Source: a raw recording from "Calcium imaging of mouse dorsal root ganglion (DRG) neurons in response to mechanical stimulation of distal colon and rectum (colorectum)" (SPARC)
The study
The authors image mouse dorsal root ganglia (T12 to S1), kept alive ex vivo and still connected to the colorectum, to characterise how sensory neurons serving the distal colon and rectum respond to mechanical and chemical stimuli, and where those neurons lie.

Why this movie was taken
It is one recording of many, not chosen for what it shows. It films the T12 ganglion of a 16-week female, zymosan group. VGLUT2 neurons express the calcium sensor GCaMP6f (brighter when calcium rises). The stimulus, read from the file name, is probably graded distension, in steps from 15 to 60 mmHg; onset times are not recorded. Only a small share of a ganglion's neurons serve the colon. Top: widefield fluorescence, reduced in size. Bottom: the same field, aligned, showing each spot's rise over baseline relative to its surroundings (black none, white 4%), lightly smoothed. It hides field-wide changes; focus shifts, movement or debris can light it up, and rings or crescents are probably dust. The 175 frames span 0 to 34.8 s, one in 12 of 2100, so brief events can be missed. Scale is not recorded; the record's pixel size and frame rate do not fit this file.

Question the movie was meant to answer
Do any neurons in this ganglion change their calcium signal during the probable distension, and if so which and when?

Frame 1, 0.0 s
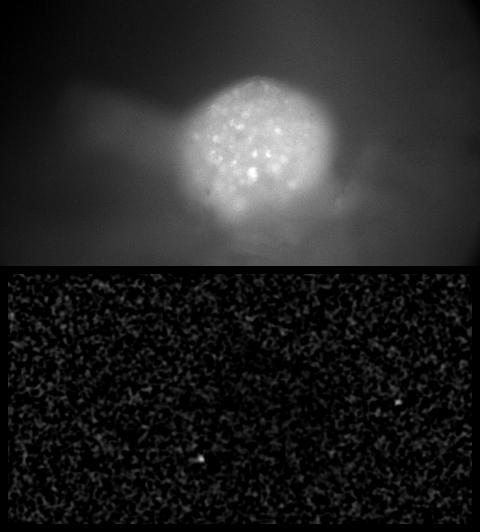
The T12 dorsal root ganglion holds the cell bodies of sensory neurons, each with one axon that splits toward the periphery and the spinal cord. Those serving the colon have endings in its wall. In general, stretch opens mechanically gated channels there, and spikes travel up the axon. Spikes that invade the soma open voltage-gated calcium channels, and GCaMP6f brightens within a fraction of a second, then fades more slowly as calcium is cleared. The probable distension steps ask which VGLUT2 neurons fire and at what pressure; zymosan, an inflammatory agent, may have sensitised them. T12 also serves skin, muscle and other viscera, so few responders, or none, would be unsurprising.

At the start, the ganglion appears to be at rest. Dozens of somata stand out from a diffuse glow of deeper, out-of-focus cells, and a nerve or root leaves one side as a blurred band. Soma brightness varies, probably with sensor expression, resting calcium and depth, so a bright cell is not necessarily an active one. No soma rises clearly above baseline. Of the two small spots in the change map, one lies outside the ganglion and the other at its margin beside a dark speck, so both are more likely debris or slight movement than neurons firing.

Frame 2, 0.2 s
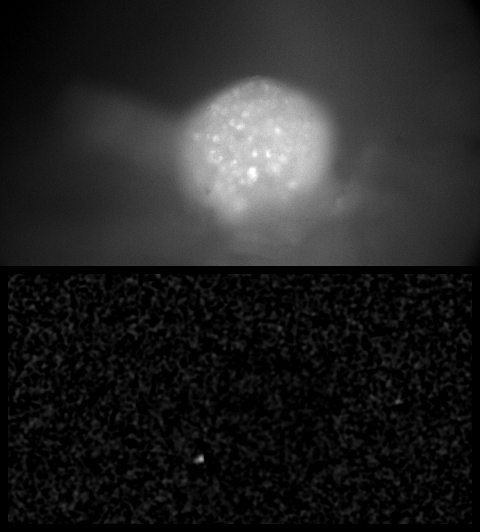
The ganglion's neurons remain at rest across these 0.2 s: no soma, bright or dim, rises above the flicker between frames. GCaMP6f can report a burst of spikes within this time, so the flat signal suggests that no visible cell has begun a strong discharge. Single spikes might raise calcium too little to show, and deep cells would be lost in the diffuse glow. Whether the colon is already being stretched cannot be told.

The change at the ganglion's margin persists, but it is still beside the dark speck and has become a wedge with a sharp, straight edge rather than filling a rounded soma. That favours a slight shift of the speck against the bright tissue over calcium entering a neuron. The spot outside the ganglion has nearly faded, and with no soma there it was probably drifting debris.

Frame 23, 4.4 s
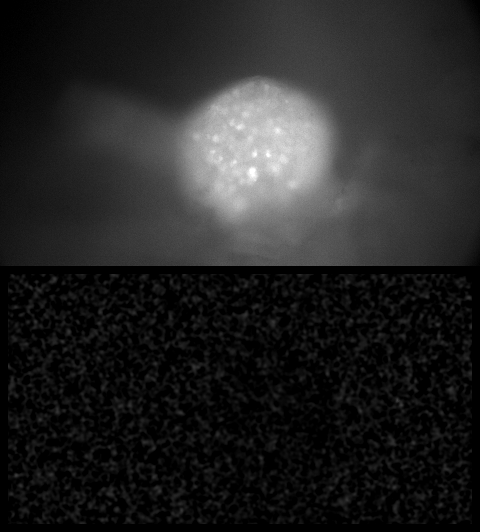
The ganglion's neurons stay quiet through these four seconds: each soma that can be followed keeps its brightness, and none rises above the flicker between frames. Most sensory neurons are silent without a stimulus, so either the probable distension has not begun or its lowest step recruits no visible T12 cell; the frames cannot separate these. There is also no sign of ongoing firing, which inflammation can provoke in other preparations, although sparse spikes or brief events between sampled frames would be missed.

The change beside the dark speck weakens by 1.6 s, is gone at 2.4 s, returns faintly at 3.0 and 3.6 s, and is gone again at 4.4 s. The fading alone could pass for calcium being cleared after a burst, and the faint return for a second burst. However, no rounded soma lights up there, so the speck or tissue edge shifting slightly remains the likelier cause.

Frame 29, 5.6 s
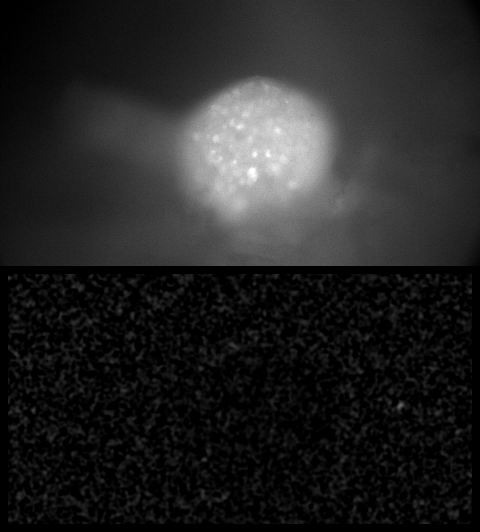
The ganglion's neurons remain quiet for another 1.2 s: no visible soma brightens and then decays as GCaMP6f would after a burst of spikes. The silence carries some weight, because flicker is lowest over the bright ganglion and a somatic rise of even 1-2% should stand out there. It still cannot exclude single spikes, activity in deep cells, or axons that fire without enough calcium entering the soma. If the colon is already under low pressure, no visible T12 neuron has been recruited; otherwise this is still rest.

Two changes appear only at 5.6 s. The brighter spot lies well outside the ganglion, where there are no somata, so it is probably drifting debris. A fainter streak lies along the ganglion's upper edge and fills no rounded cell body, which suggests noise or slight edge movement. The change beside the dark speck has not returned, giving no support to repeated firing there.

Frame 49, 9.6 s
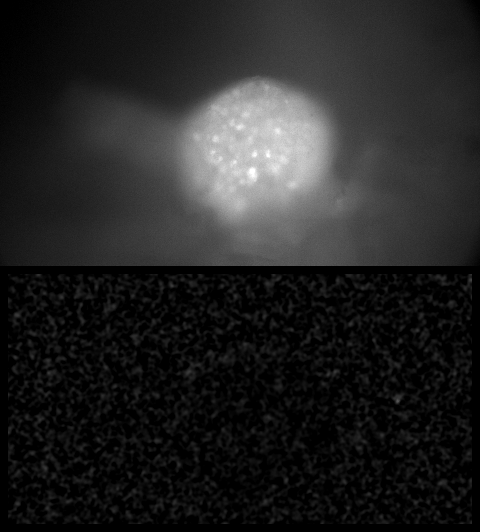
The colon is probably being distended now, yet the ganglion's neurons show no clear response. Between 5.6 and 5.8 s the whole ganglion shifts by a tiny fraction of a soma's width, then holds its new position to 9.6 s, as if filling of the colon were tugging on the attached nerve. A published protocol for this kind of preparation begins with a 5 s step at 15 mmHg [PMC6513768], so this may be that lowest step, although no pressure is recorded here. Faint streaks along the upper edge at 6.2 and 9.6 s follow the tissue outline and fit this shift.

No visible soma rises and stays up, as GCaMP6f would for several frames after a strong burst. If the pressure is low, this suggests that it recruits none of the visible cells strongly. It does not rule out zymosan sensitisation, weak firing or activity in deep cells.

A tiny spot at the ganglion's blurred lower margin is faint at 7.6 s, slightly clearer at 9.0 s and gone at 9.6 s. It matches no resolvable soma. The spot outside the ganglion returns in nearly the same place, so fixed dust or attached debris now seems likelier than drifting debris.

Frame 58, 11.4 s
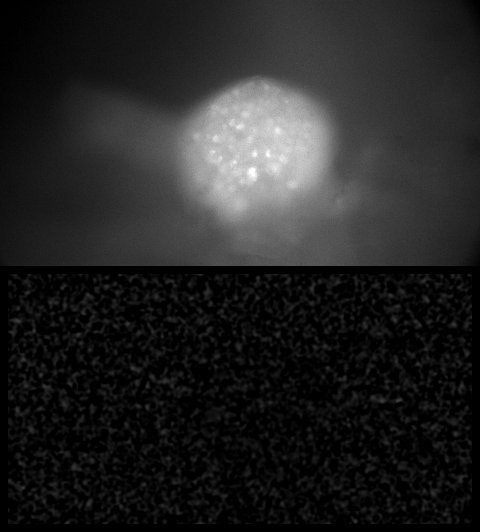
The ganglion's neurons stay quiet as the probable first distension ends. Between 10.2 and 10.6 s the ganglion slides back to its starting position, about 5 s after it was displaced, which fits the colon emptying and the pull on the nerve relaxing. No visible soma gains calcium, either abruptly as in a burst or as a gradual climb, and none brightens on release, as a neuron firing at the end of a stretch would. The change map hides brightening shared by the whole field, but this matters little here: colonic neurons should be a scattered minority, so a responder would stand out against silent neighbours. The likeliest reading is that this first, presumably lowest, step stayed below the threshold of every clearly visible cell, or drove them too weakly to detect.

The faint spot at the ganglion's lower margin does not return clearly, so it was probably noise or slight movement. The spot outside the ganglion lasts until 10.4 s, is lost at 10.8 s, and a faint streak lies near the same place at 11.2 and 11.4 s. With no somata there, this fits dust or debris shifting relative to the aligned tissue, not neuronal calcium.

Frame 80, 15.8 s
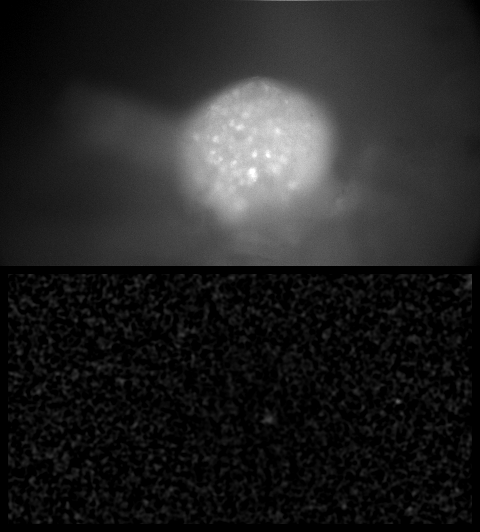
A second, stronger distension has probably begun, and one neuron in the upper ganglion may be answering weakly. Between 12.0 and 12.4 s the ganglion shifts again, nearly twice as far as during the first displacement, and then holds still. While it is held, a soma-sized area of the upper ganglion climbs gradually, from near baseline at 12 s to roughly 0.4-0.5% at 15-16 s. Because the tissue is not moving then, slowly accumulating calcium from repeated spikes is plausible. The rise is small, however, and a slow focus change remains possible.

A patch of about 1% also appears near the middle of the ganglion at 15.8 s, over one of the bright somata, where there was none at 15.0 s. A rise within 0.8 s could follow a short burst, and equally bright neighbours stay flat. But the patch is ragged and wider than the soma, and the jump at that cell is no larger than chance changes elsewhere in the ganglion, so a single frame does not establish a response.

A spot at the ganglion's lower margin at 12.2 s coincides with the shift and does not last. The spot outside the ganglion comes and goes in one place, which favours fixed dust.

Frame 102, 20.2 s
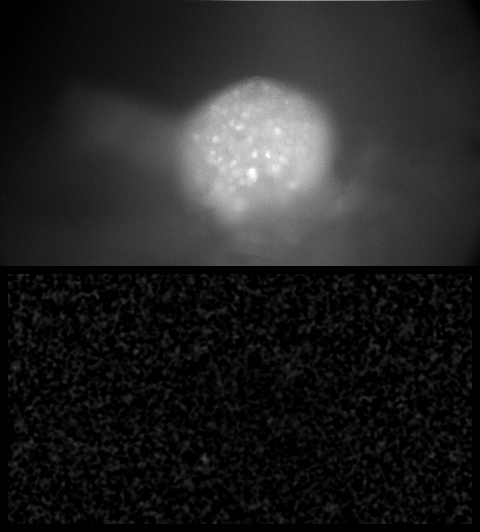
The probable second distension ends and a third begins in this interval, and the neuron in the upper ganglion is the only place that keeps a raised signal across both. The ganglion slides back between 16.6 and 17.0 s and is displaced again at 18.4 to 18.6 s, this time also sideways, which suggests a stronger pull from the colon. The upper cell's patch is about 0.7% above baseline at 16.4 s, weakens without vanishing after release, and is 0.7-1% from 18.8 to 20.2 s. Weak firing that follows stretch would look like this, but so could a deep cell shifting in focus each time the tissue moves. Other resolvable somata show no clear sustained rise.

The patch seen near the middle at 15.8 s is gone by 16.6 s and does not return clearly through 20.2 s. A small burst could have faded that fast, but one faint, ragged frame cannot establish it.

At the blurred lower margin, a small spot appears at 17.2, 18.8 and 20.2 s and is absent in between. The first two times follow the tissue's shifts, and the spot is narrow, lies beside the dark speck and fills no visible soma, so movement there is the likely cause.

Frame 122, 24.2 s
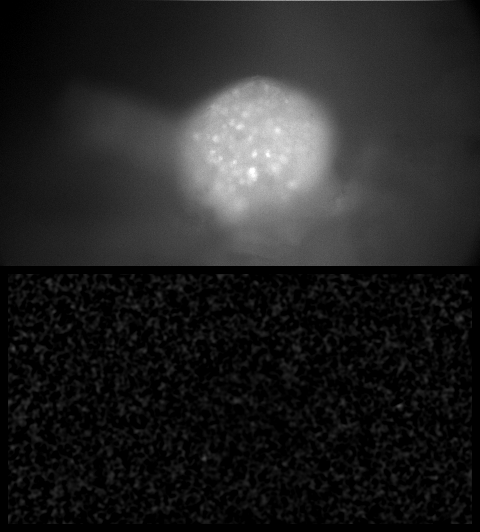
A small neuron just below the middle of the ganglion probably fires during the third distension. Its signal climbs from about 0.3% above baseline at 20.6 s to roughly 1.2% at 22.2 to 22.6 s and falls to 0.6% by 23.0 s, all while the ganglion is held in one displaced position. A rise over more than a second followed by a decay fits a train of spikes loading calcium into the soma, which then clears it; with the tissue still, a shift cannot explain it easily. Nowhere else in the ganglion rises comparably. The cell starts about two seconds or more into the stretch, so a delayed or slowly building discharge would have to be assumed.

The ganglion slides back between 23.2 and 23.6 s. The upper ganglion's diffuse patch, present through much of the stretch, weakens at release, and a faint patch shows to the right of the middle around 23.6 s. Both remain uncertain because the tissue was moving.

The spot at the lower margin is clearest at 22.8 s and shrinks to a point by 24.2 s. It lies beside the dark speck, is smaller than most somata and changes shape, so the speck shifting against bright tissue remains likelier than calcium.

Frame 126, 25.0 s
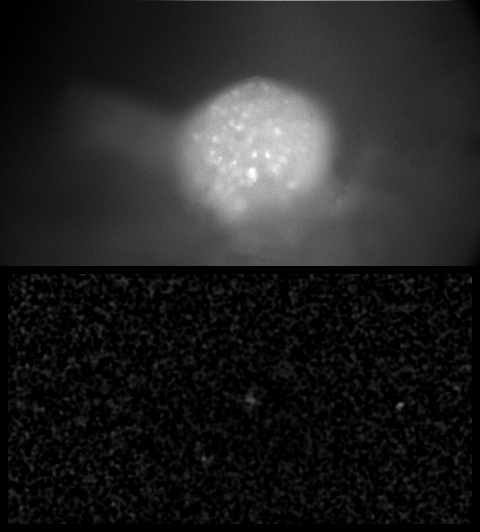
A second neuron, near the middle of the ganglion, starts to gain calcium just before the probable fourth distension. Its signal lifts from about 24.2 s, reaches roughly 0.9% above baseline by 24.8 s and exceeds 1% at 25.0 s. GCaMP6f would climb like this if repeated spikes brought calcium in faster than the soma cleared it. The ganglion is displaced again only between 24.8 and 25.0 s, farther sideways than before, so most of the rise came while the tissue was still and relaxed. That makes movement a poor explanation for the onset, but it also means that this stretch did not visibly start the firing; spontaneous activity or an after-effect of the previous stretch are guesses.

The much brighter somata nearby show no matching rise. The patch is ragged and blurred and outlines no single soma, so a deeper cell seen through scattering tissue is plausible. It is not the cell of the 15.8 s patch, which lay about three soma widths away.

The spot outside the ganglion, where no somata lie, brightens at the moment of the displacement, as expected of dust or debris when the tissue is realigned. The lower-margin spot beside the speck persists without a clear rise and decay.

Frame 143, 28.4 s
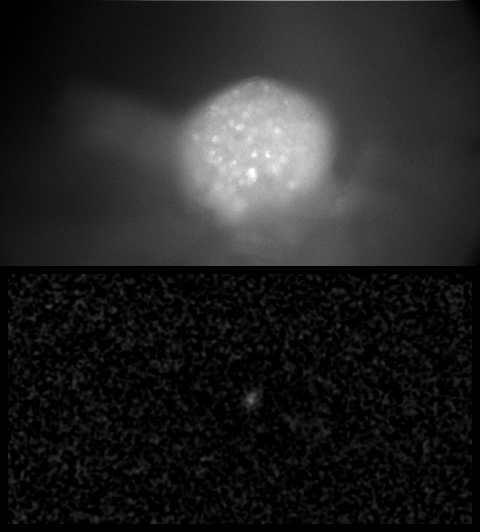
The neuron near the middle of the ganglion is now probably firing through the fourth distension. The ganglion keeps its displaced position throughout, farther sideways than in any earlier displacement. The cell's patch is present in every frame since 25.0 s. It dips to about 0.8% around 26.2 to 26.8 s, then strengthens to roughly 1.5% above baseline at 28.4 s, when it is more compact and rounded. The second climb happens with the tissue still, and the cell is much brighter than at the third displacement, when the tissue lay almost as far over, so neither shift nor tilt explains it easily. In related ganglion recordings GCaMP6f returns to baseline within 1-2 s of a spike [PMC6513768], so more than three seconds of raised signal implies repeated spikes. The patch overlies dim tissue between brighter somata, which suggests a weakly labelled or deeper cell. The later build-up would suit a slowly adapting stretch-sensitive neuron, although the first rise preceded the displacement.

The small cell just below it rises again to about 1.2% at 25.6 s and then eases. A faint haze to the right and slightly below barely exceeds flicker. The lower-margin spot wavers beside the speck and still resembles no soma.

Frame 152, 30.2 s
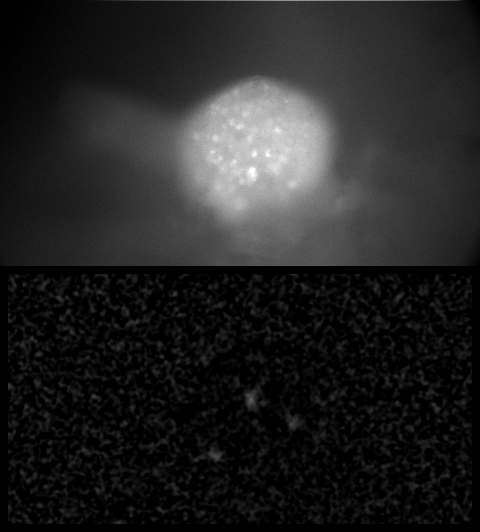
The middle neuron reaches its peak as the probable fourth distension ends, and a neuron in the lower ganglion starts to respond at that moment. The middle cell is highest around 29.4 to 29.6 s, at about 1.5%, and has begun to fall by 30.2 s. The ganglion is released between 29.6 and 30.0 s, so this decline could reflect firing that slows once the colon relaxes. The lower cell is still flat at 29.2 s; the point seen then lies beside it, at the dark speck. From about 29.6 s a separate, soma-sized patch rises to roughly 1% by 30.2 s. Because its onset coincides with release, it is not recruitment by rising pressure; an off-response, a delayed burst or spontaneous firing are possible, and movement alone could still contribute in this moment.

To the right of the middle, the haze persists from 28.8 s as a weak patch and reaches nearly 0.9% by 30.2 s. It remains the weakest of the three, because it rose little over earlier stretches. The small cell below the middle fades towards the flicker at release. The bright somata show no comparable sustained rise.

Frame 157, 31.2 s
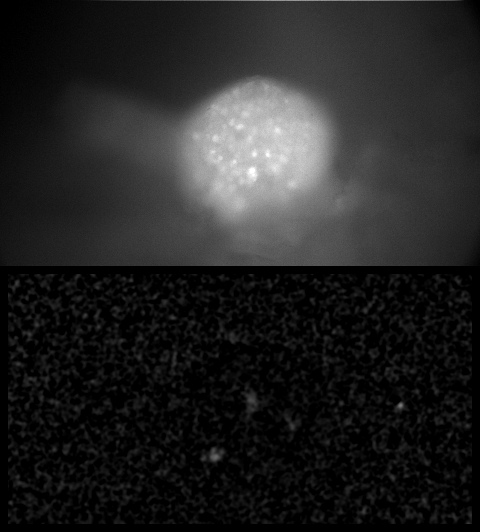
The neuron in the lower ganglion is now holding or slightly raising its calcium while the middle one slowly loses it. The ganglion has returned close to its unstretched position and is nearly still, so this is probably after the last distension. The lower cell's patch brightens to roughly 1.5% above baseline by 31.2 s. In earlier relaxed intervals, with the ganglion in nearly the same place, no patch showed there, which makes focus or tilt a poor explanation and calcium entering during continued spiking more likely. In a separate recording of this ganglion the same place also lit up as a rounded soma. The small lobe beside it sits at the dark speck, where a bright spot was present well before this cell rose, so it is probably not part of the neuron.

The middle neuron falls to about 1% but stays raised, as calcium would if firing slowed after the colon relaxed. The patch to its right weakens and then flickers without a clear trend. The spot outside the ganglion returns and a thin streak appears near the tissue edge, but the ganglion itself moves little, so these need not affect the somata.

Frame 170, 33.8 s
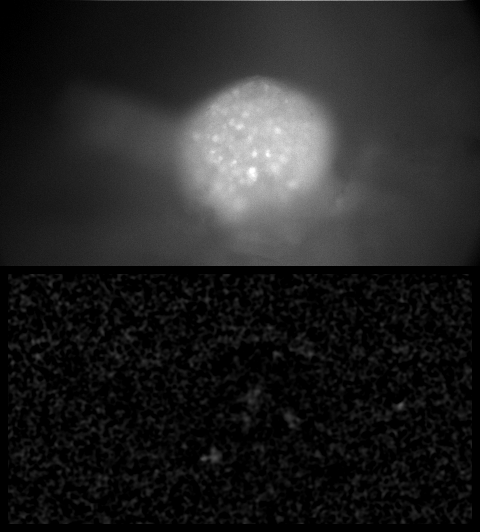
The neuron in the lower ganglion is now the steadiest responder, holding its calcium up for about two more seconds and beginning to fall only after about 33.4 s. Its patch eases from roughly 1.5% to about 1% above baseline by 33.8 s. In related ganglion recordings GCaMP6f decays within 1-2 s of a spike [PMC6513768], so a plateau this long implies continued spiking, here after the stretch has probably ended. The ganglion does not move in this interval, which argues against a tissue shift as the cause. The lobe beside the cell stays at the dark speck and does not follow the cell's course.

The middle neuron loses about a third to a half of its signal, becoming diffuse and closer to the flicker from 33.0 s, as calcium would if firing slowed and clearance took over. The patch to its right dims around 32.0 s and is near 0.8% at 33.8 s, but these swings are within its usual flicker, so renewed firing cannot be claimed. The spot outside the ganglion and faint patches in the upper ganglion come and go without any tissue movement. A lasting after-discharge is one guess for the lower cell; spontaneous firing is another.

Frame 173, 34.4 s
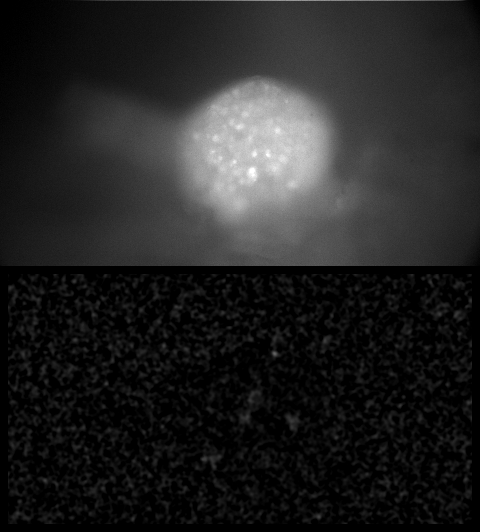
The neuron in the lower ganglion is losing calcium. Its soma falls from about 1.2% above baseline at 33.8 s to about half that at 34.4 s, so its plateau has ended, while the lobe at the dark speck lingers and makes the patch look elongated. A fall over about half a second fits spiking that slows or stops while calcium is cleared. The ganglion is still, so tilting need not be invoked. The patch to the right of the middle stays faintly raised. The middle neuron's signal is now a weak, partly ring-shaped haze; a rim of labelled cytoplasm around an unlabelled nucleus would look like this, which is a guess.

Near the upper margin, a point jumps to about 2% within 0.2 s at 34.0 s, holds at 34.2 s and is roughly halved by 34.4 s. This fast rise and slower fall suit a short burst in a small cell, and the tissue does not move at that moment. It is smaller than most somata, so drifting debris remains possible and it stays a candidate only. So far, most visible neurons have shown no comparable change.

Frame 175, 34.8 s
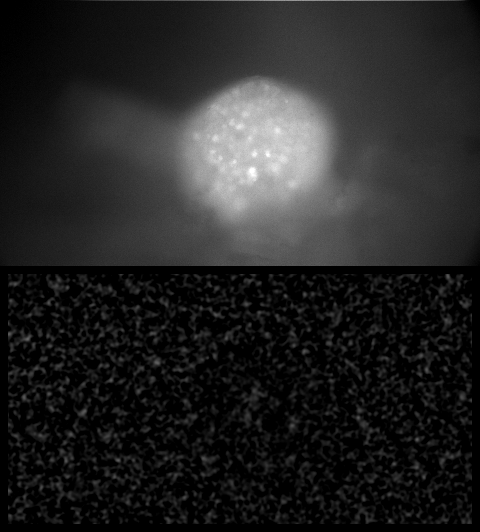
The ganglion ends the recording with activity subsiding, about five seconds after the last probable distension ended. At 34.6 s the place to the right of the middle still holds a weak patch of nearly 1%, while the middle and lower neurons are faint. By 34.8 s these merge with the flicker, but flicker rises across the whole field in this last frame and could bury such small signals, so the ending cannot be timed. The point near the upper margin fades by 34.6 s and is gone at 34.8 s, as a short burst would, though debris is not excluded.

Overall, most visible T12 neurons stayed silent through four displacements of the ganglion that probably mark four steps of distension. The middle neuron and the lower one are the most convincing, the small cell below the middle is next, and the places to the right and in the upper ganglion are weak. Their rises began late, at the third and fourth displacements or at release, rather than with each stretch. This is compatible with a few high-threshold or after-discharging neurons, but also with spontaneous firing. No effect of zymosan can be inferred from one recording.

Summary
Sensory neurons in the T12 ganglion would report colon stretch by opening mechanically gated channels at their endings and sending spikes along the axon. Spikes that invade the soma let calcium in, and GCaMP6f reports the rise.

The ganglion is displaced and released four times, at about 5.7-10.3, 12.2-16.8, 18.5-23.3 and 24.9-29.8 s, by a small fraction of a soma's width that tends to grow from step to step. This matches 5 s distension steps at 15, 30, 45 and 60 mmHg, used before in such preparations [PMC6513768], and recurs at nearly the same times in another distension recording of this ganglion, while a shear recording shows a different pattern. Most visible neurons showed no detectable response. A small cell below the middle rose to about 1.2% at 22.2-22.6 s and again at 25.6 s. The middle neuron rose from about 24.2 s, peaked near 1.5% at 29.4-29.6 s and then declined. A neuron in the lower ganglion rose from 29.6 s, held near 1.5% until 33.4 s and fell. Weaker changes in the upper ganglion and to the right of the middle may be calcium or focus.

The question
The movie answers this in part. Two neurons probably changed their calcium: the middle one from about 24.2 s and the lower one from 29.6 s; the small cell below the middle is a third, at 22 s and 25.6 s. Each exceeds anything else in the ganglion when frames with the tissue held in one position, or nearly the same one, are compared, so movement is a poor explanation. Frames at 22.4, 28.4 and 31.2 s show them near their strongest, against their absence at 9.6 s. Stretch as the cause is less secure. The middle neuron built up and declined with the fourth step but began about 0.7 s before it, and the lower one began on release. None followed all four steps, as a low-threshold neuron should. The pressures are inferred, not recorded, and weak or deep responders may have been missed.

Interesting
1. The lower neuron's place also lit up as a rounded soma at the start of a separate shear recording of this ganglion, before the tissue showed any shift, and the middle and small cells' places lit there too. That supports real somata, moderately to strongly, but also suggests that they can fire without distension. Repeated, time-stamped distensions and unstimulated recordings would separate these.

2. The lower neuron rose as the fourth step ended and stayed up for nearly 4 s. An off-response, an after-discharge or chance spontaneous firing could do this; confidence in any one is low. All 2100 frames with a pressure trace, and several repeats, would show whether it is tied to release.

3. The clearest responders lie in dim or blurred tissue, while the brightest somata showed no comparable rise. Responders may be deep or weakly labelled, or the bright cells may serve other organs or be unhealthy. Confidence is low to moderate. Retrograde tracing from the colon, optical sectioning and a final potassium depolarisation would test this.

